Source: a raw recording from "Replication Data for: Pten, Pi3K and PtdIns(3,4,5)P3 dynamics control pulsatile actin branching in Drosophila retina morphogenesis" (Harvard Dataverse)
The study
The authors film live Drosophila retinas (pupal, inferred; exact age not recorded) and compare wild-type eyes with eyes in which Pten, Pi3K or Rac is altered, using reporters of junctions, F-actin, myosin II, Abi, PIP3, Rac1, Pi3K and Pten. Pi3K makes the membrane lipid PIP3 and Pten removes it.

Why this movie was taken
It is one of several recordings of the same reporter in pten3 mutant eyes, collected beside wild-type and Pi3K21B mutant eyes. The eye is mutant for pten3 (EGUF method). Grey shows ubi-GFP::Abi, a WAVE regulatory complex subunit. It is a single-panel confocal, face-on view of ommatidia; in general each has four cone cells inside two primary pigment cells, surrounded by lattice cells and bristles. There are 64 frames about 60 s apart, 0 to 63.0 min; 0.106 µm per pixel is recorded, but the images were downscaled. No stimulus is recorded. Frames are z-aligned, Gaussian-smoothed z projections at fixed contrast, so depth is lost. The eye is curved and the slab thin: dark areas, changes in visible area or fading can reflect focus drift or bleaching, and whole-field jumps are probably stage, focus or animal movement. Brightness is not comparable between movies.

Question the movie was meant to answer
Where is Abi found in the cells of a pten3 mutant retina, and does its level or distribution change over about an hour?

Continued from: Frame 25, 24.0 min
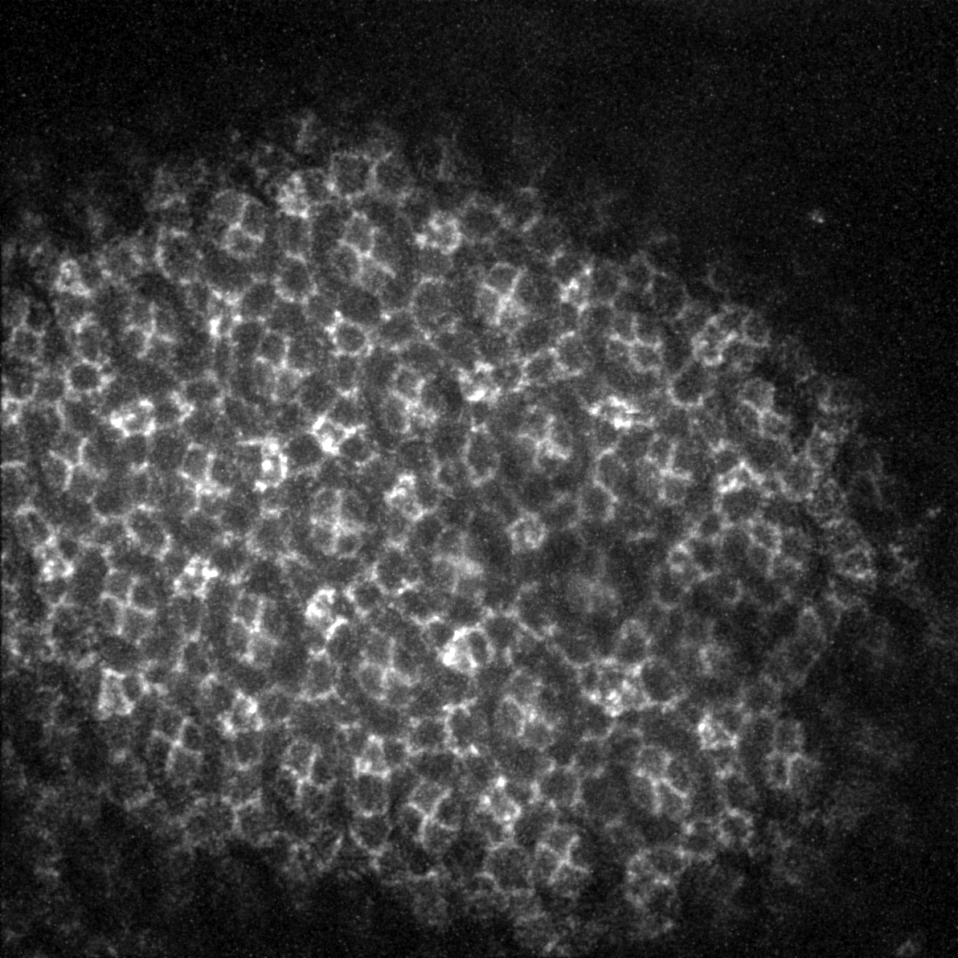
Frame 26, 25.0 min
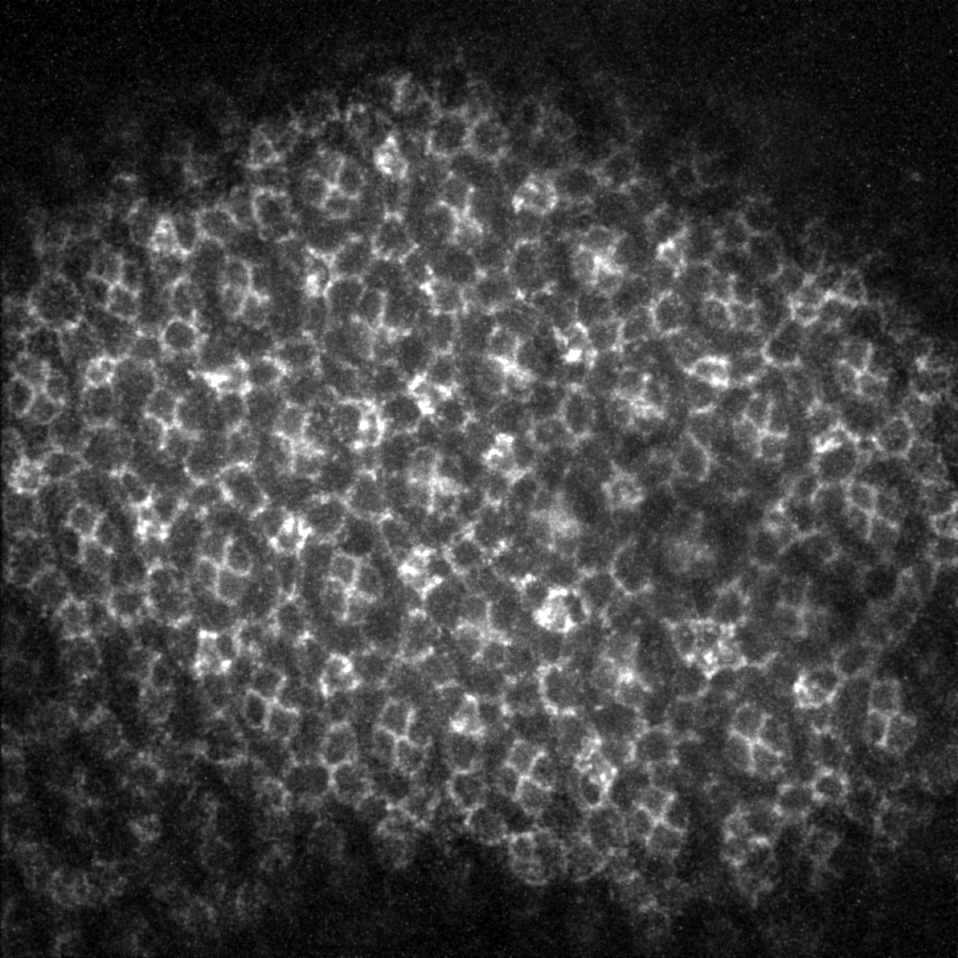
The pten3 mutant retina keeps its Abi arrangement through a sudden one-minute shift of the whole sheet. Bristle groups, cone-cell quartets and the lattice cells between them all move together and keep their neighbours, so the animal or stage moved; cells did not rearrange. The two hazy quartets right of the centre stay hazy in their new place, so the blur travels with the tissue. This supports their cone-cell contacts lying outside the sampled depth at that part of the dome.

Lattice borders near the right rim become crisper, and a quartet below the hazy pair gains a faint cross, while one near the upper centre blurs from a sharp cross into an Abi-rich star. A bristle group in the upper right changes from a ragged patch to an elongated ring. These mixed changes coincide with the jump, so altered sampling explains them better than WAVE recruitment. The smaller group above the hazy pair now shows a faint core within its ring, modestly consistent with a shaft-in-socket structure.

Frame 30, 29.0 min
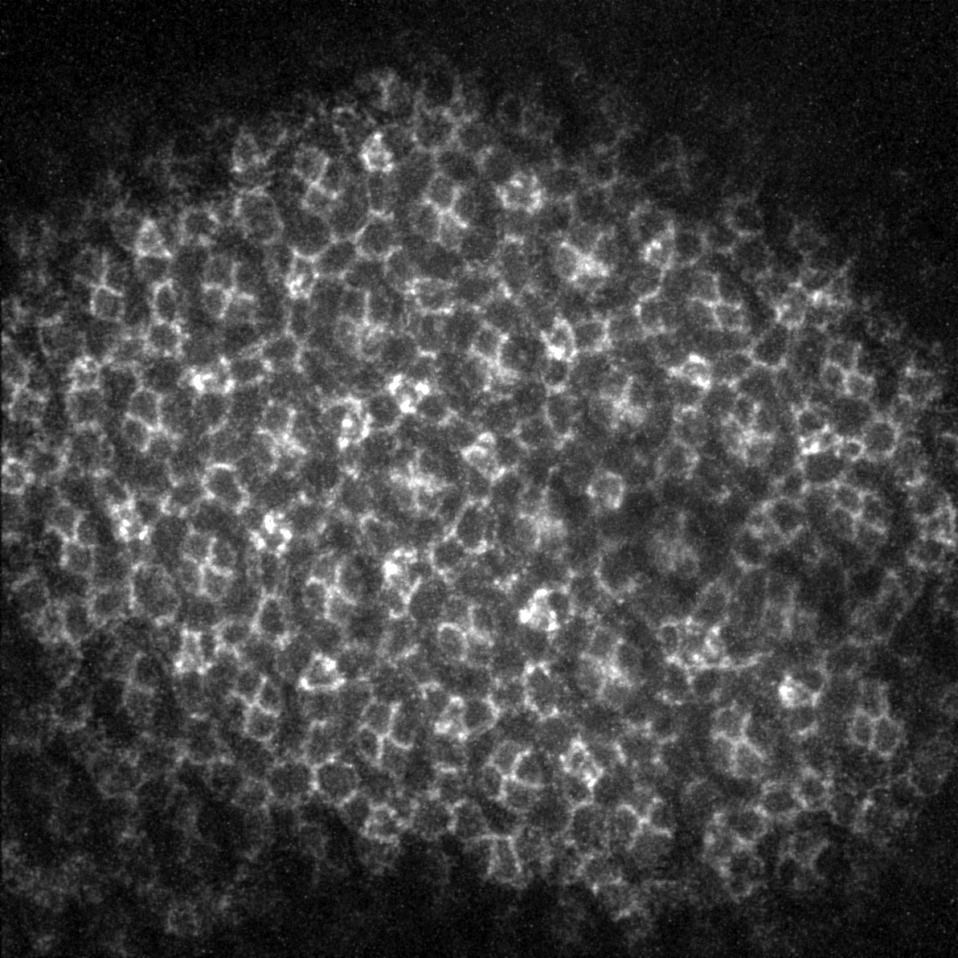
The pten3 mutant retina keeps Abi at the same borders and cone-cell contacts, and the sheet drifts slightly. One bristle group is especially informative. The one just above and left of the central quartet holds an Abi-rich spot in all five frames, while the rim around it goes from a partial arc to a nearly closed ring by 28 min and still surrounds the spot at 29 min. A core that outlasts changes in its rim strengthens the shaft-in-socket reading, though cell identity remains unproven without a marker. The group below and left briefly forms a ring around a spot at 28 min, then breaks into Abi-rich patches, probably because sampled depth shifts or its membranes remodel.

The lattice contact that had gained Abi beside the quartet above the ring-shaped group peaks at 25 to 26 min and loses much of the excess by 27 min, so WAVE complex probably gathers at single contacts for several minutes and then leaves. The cell below the lower-left group, which had narrowed, is widening again.

Several upper quartets gain clearer crosses, while the central one stays hazy and the pair to its right stays blurred. This unevenness again fits the domed eye better than a tissue-wide change in WAVE recruitment.

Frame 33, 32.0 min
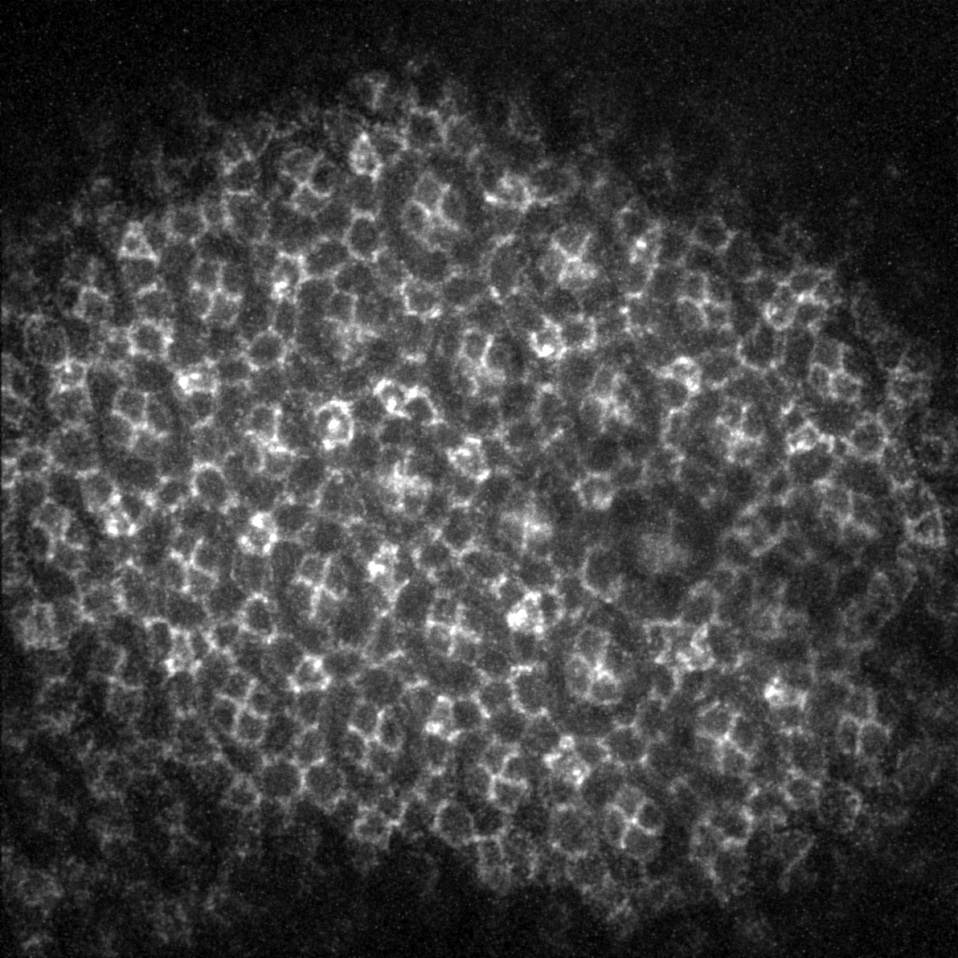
The pten3 mutant retina keeps Abi at the same borders, cone-cell contacts and bristle groups, and the sheet drifts sideways with no clear neighbour exchange or net Abi change.

The bristle group above and left of the central quartet gives the cleanest view yet of one small Abi-outlined profile inside another. Its rim is narrow and elongated at 30 min, then opens into a nearly complete round ring by 32 min, with the Abi-rich core still inside. This further supports a shaft wrapped by a socket cell. Its right-hand neighbour changes differently, opening from a compact cluster into a small loop joined to an arc around an adjacent cell, so the groups still show no shared WAVE surge.

The quartet below the centre gains a well-defined cross by 32 min. The central one sharpens briefly at 31 min, then blurs again, and the one farther right stays hazy. Such reversible, local changes fit shifting depth on the dome better than lasting Abi recruitment.

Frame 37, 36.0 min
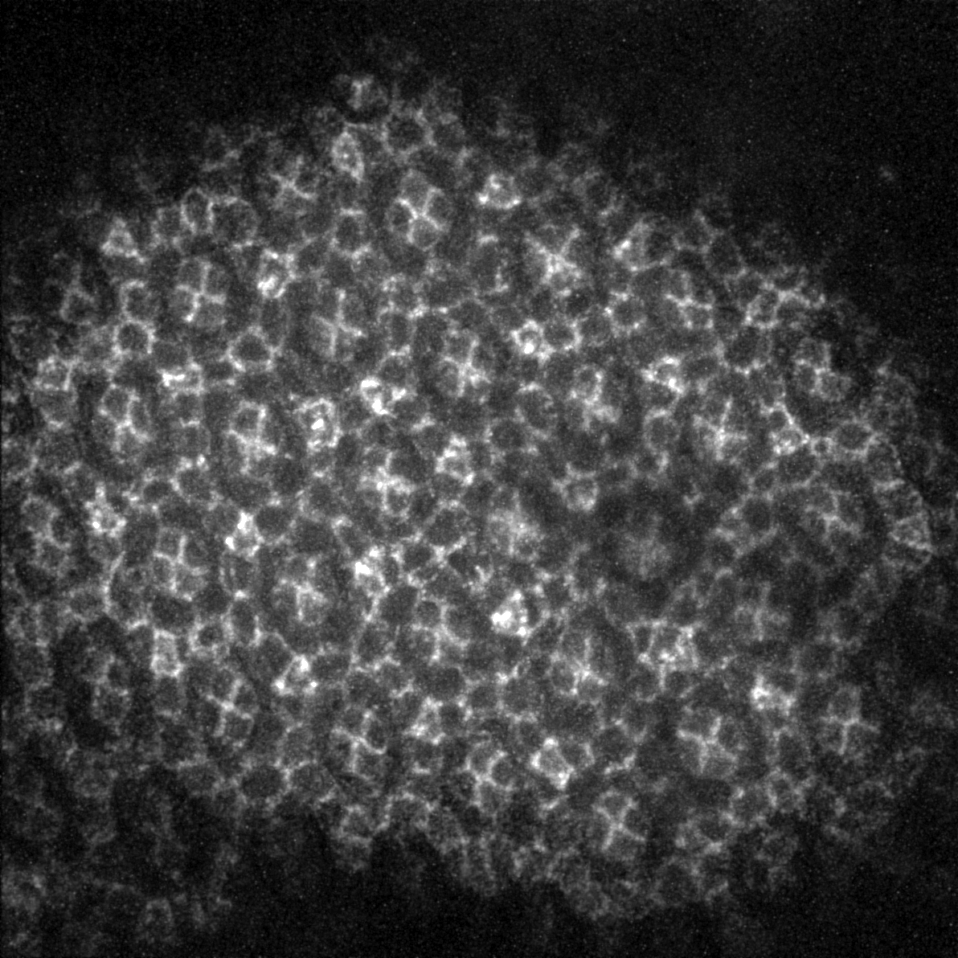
The pten3 mutant retina still holds Abi at the same borders, cone-cell contacts and bristle groups as the sheet drifts, with no clear neighbour exchange or net change. The cone cells change in opposite directions by location. The quartet left of the ring-shaped bristle group resolves from a partial cross into four outlined cells, and those above it sharpen too. The quartet below the centre instead loses its clean cross by 35 to 36 min, and the one right of centre turns hazier. A tilt of the dome relative to the slab explains this graded swap better than tissue-wide WAVE recruitment.

The ring-shaped bristle group keeps its Abi-rich core in all five frames while its rim becomes thinner and more beaded, further support for a lasting shaft inside a socket. Its right-hand neighbour loses the loop and arc, becoming a forked patch, whereas the group below and left clears from a filled cluster at 32 to 33 min into a small ring with an Abi-rich cap.

Two lattice cells widen: the one below that lower-left group and the small one beside the group below the central quartet each gain roughly 15%. Individual lattice cells thus keep changing apical size without exchanging neighbours that I can see.

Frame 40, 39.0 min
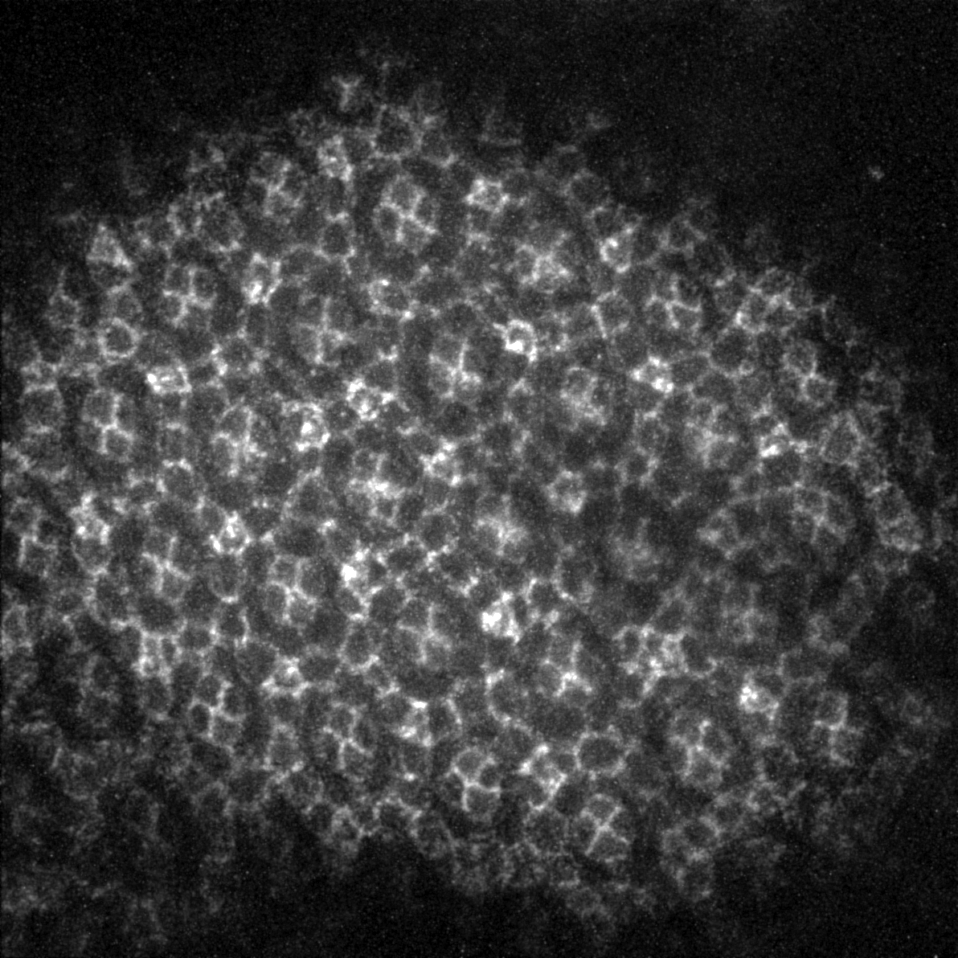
The pten3 mutant retina keeps Abi at the same cell borders, cone-cell contacts and bristle groups as the sheet drifts. I see no clear neighbour exchange or net Abi change. The cone cells partly reverse the previous swap: several quartets in the lower half, including the one below and left of the central quartet, resolve from hazy crosses into outlined cells. Meanwhile the quartet left of the ring-shaped bristle group and one near the upper rim blur. Such a reversal fits the dome tilting back through the slab better than Abi moving between cone cells.

The ring-shaped bristle group keeps its Abi-rich core throughout, though by 39 min the core lies close to the rim's lower side. The group below and left keeps its small ring, and by 39 min a separate Abi-rich spot lies inside it, below the bright cap. That suggests a shaft-in-socket arrangement whose core goes in and out of clear view, though membrane remodelling remains possible.

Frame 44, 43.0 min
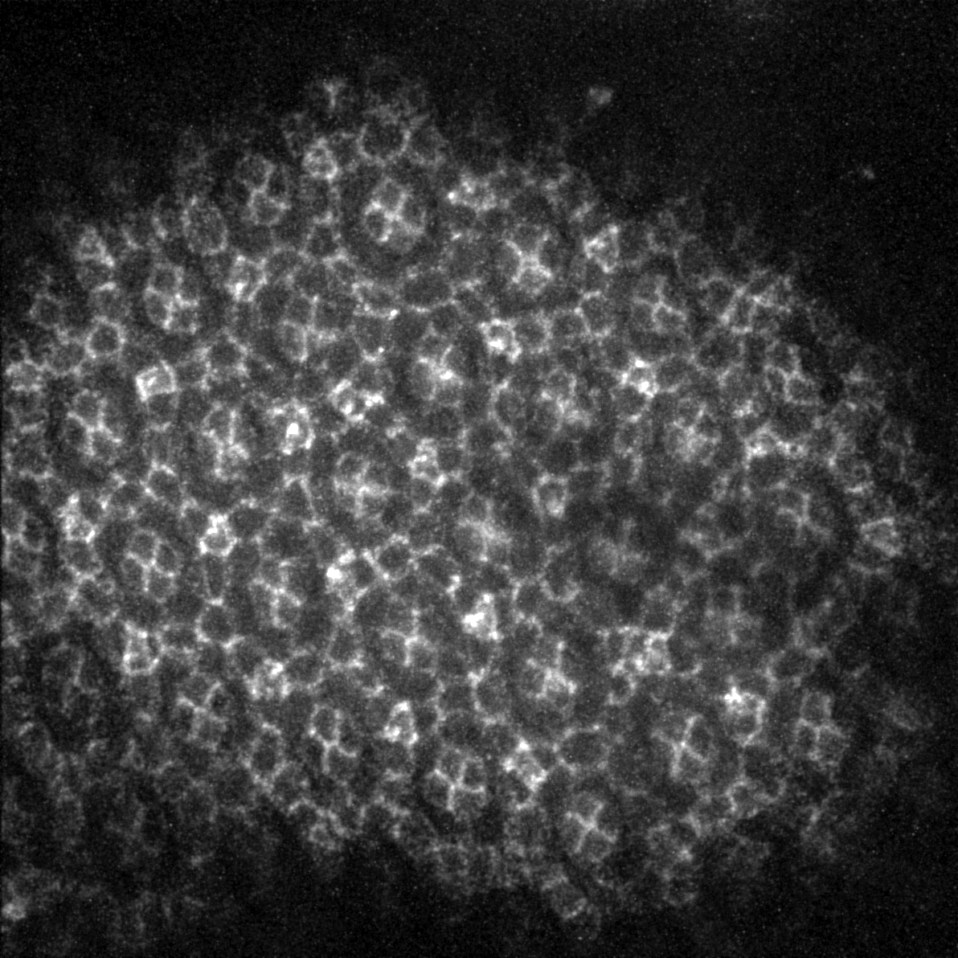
The pten3 mutant retina keeps Abi at cell borders and bristle groups as the sheet drifts, with no clear neighbour exchange or net change. A quartet near the upper rim resolves from a hazy star into a crisp cross from 40 min, while one below and left of it loses its sharp cross and quartets in the lower left become hazier. This again fits the dome tilting through the slab better than WAVE moving between cone cells.

The ring-shaped bristle group keeps its Abi-rich core in all five frames, and by 43 min the core is elongated within an uneven rim, as a shaft cut at another level would be. The group below and left instead loses its central spot and ends as a hollow ring, so its core is less reliably seen.

Beside the bristle group below the central quartet, one lattice cell's apex widens from a small wedge at 39 min to a rounded profile by 43 min, and its beaded border becomes a nearly continuous Abi outline. The cell may be expanding as WAVE-driven actin pushes its contacts outward, but better focus on its junctions could also complete the outline.

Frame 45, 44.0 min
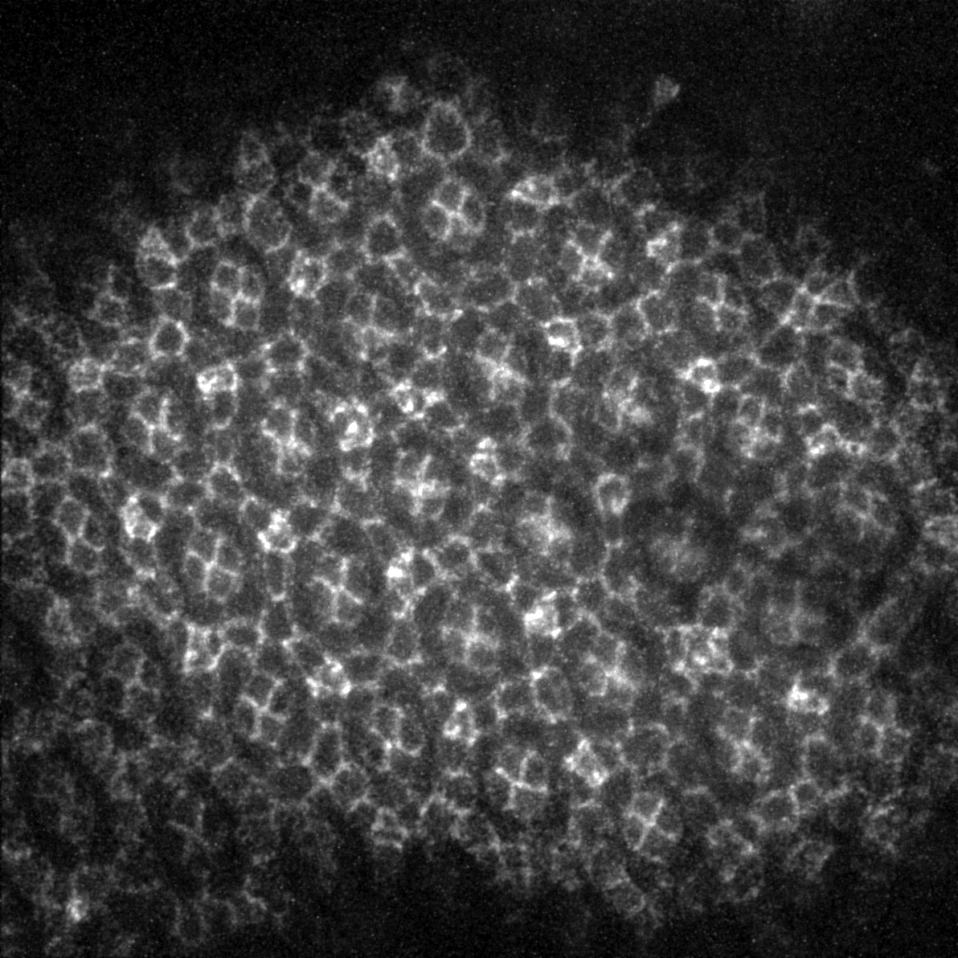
The pten3 mutant retina keeps Abi at the same borders, cone-cell contacts and bristle groups through another sudden one-minute shift of the whole sheet, like the one at 25 min. Clusters, quartets and lattice cells travel together and keep their neighbours, so the animal or stage moved and the cells did not rearrange.

The jump also changes which cone-cell contacts are sampled. In the left half, two quartets below the ring-shaped bristle group gain clearer Abi crosses, while toward the lower right a sharp cross blurs and a nearby bristle group collapses from an open ring into a compact patch. The hazy quartet right of centre stays hazy in its new place. Such opposite, simultaneous changes fit a tilted dome better than WAVE recruitment in some ommatidia and loss in others.

The ring-shaped group still holds its Abi-rich core, now within a fuller lower rim. Its persistence through the jump is consistent with a shaft inside a socket.

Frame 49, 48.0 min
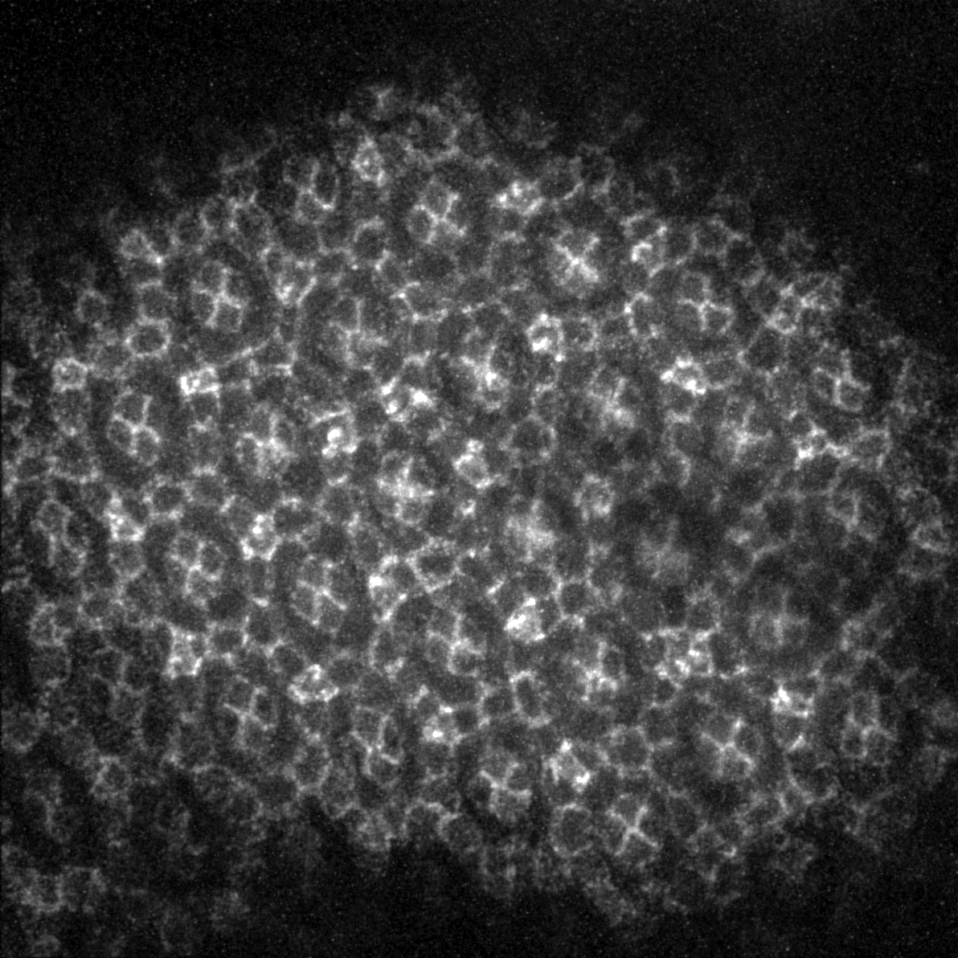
The pten3 mutant retina keeps Abi at the same borders, cone-cell contacts and bristle groups as the sheet drifts, with no clear neighbour exchange or net change. Quartets toward several edges sharpen together: a hazy one in the lower right becomes a crisp cross by 48 min, and others near the left, right and upper rims gain clean contacts. The central quartet and the pair to its right stay hazy, while lattice cells at the very top fade. Sharpening around the flanks but not the centre suggests the slab now meets cone-cell contacts on the slope of the dome, rather than WAVE being recruited there.

The ring-shaped bristle group keeps its Abi-rich core in all five frames while its rim thins and breaks. In the group below and left the ring persists, and a separate Abi-rich spot becomes distinct inside it again by 47 to 48 min. A spot that comes back within a lasting ring favours a shaft inside a socket that passes in and out of clear view, although membrane remodelling remains possible.

The small lattice cell beside the group below the central quartet widens by more than a quarter over these four minutes, so cell-by-cell changes in apical size continue.

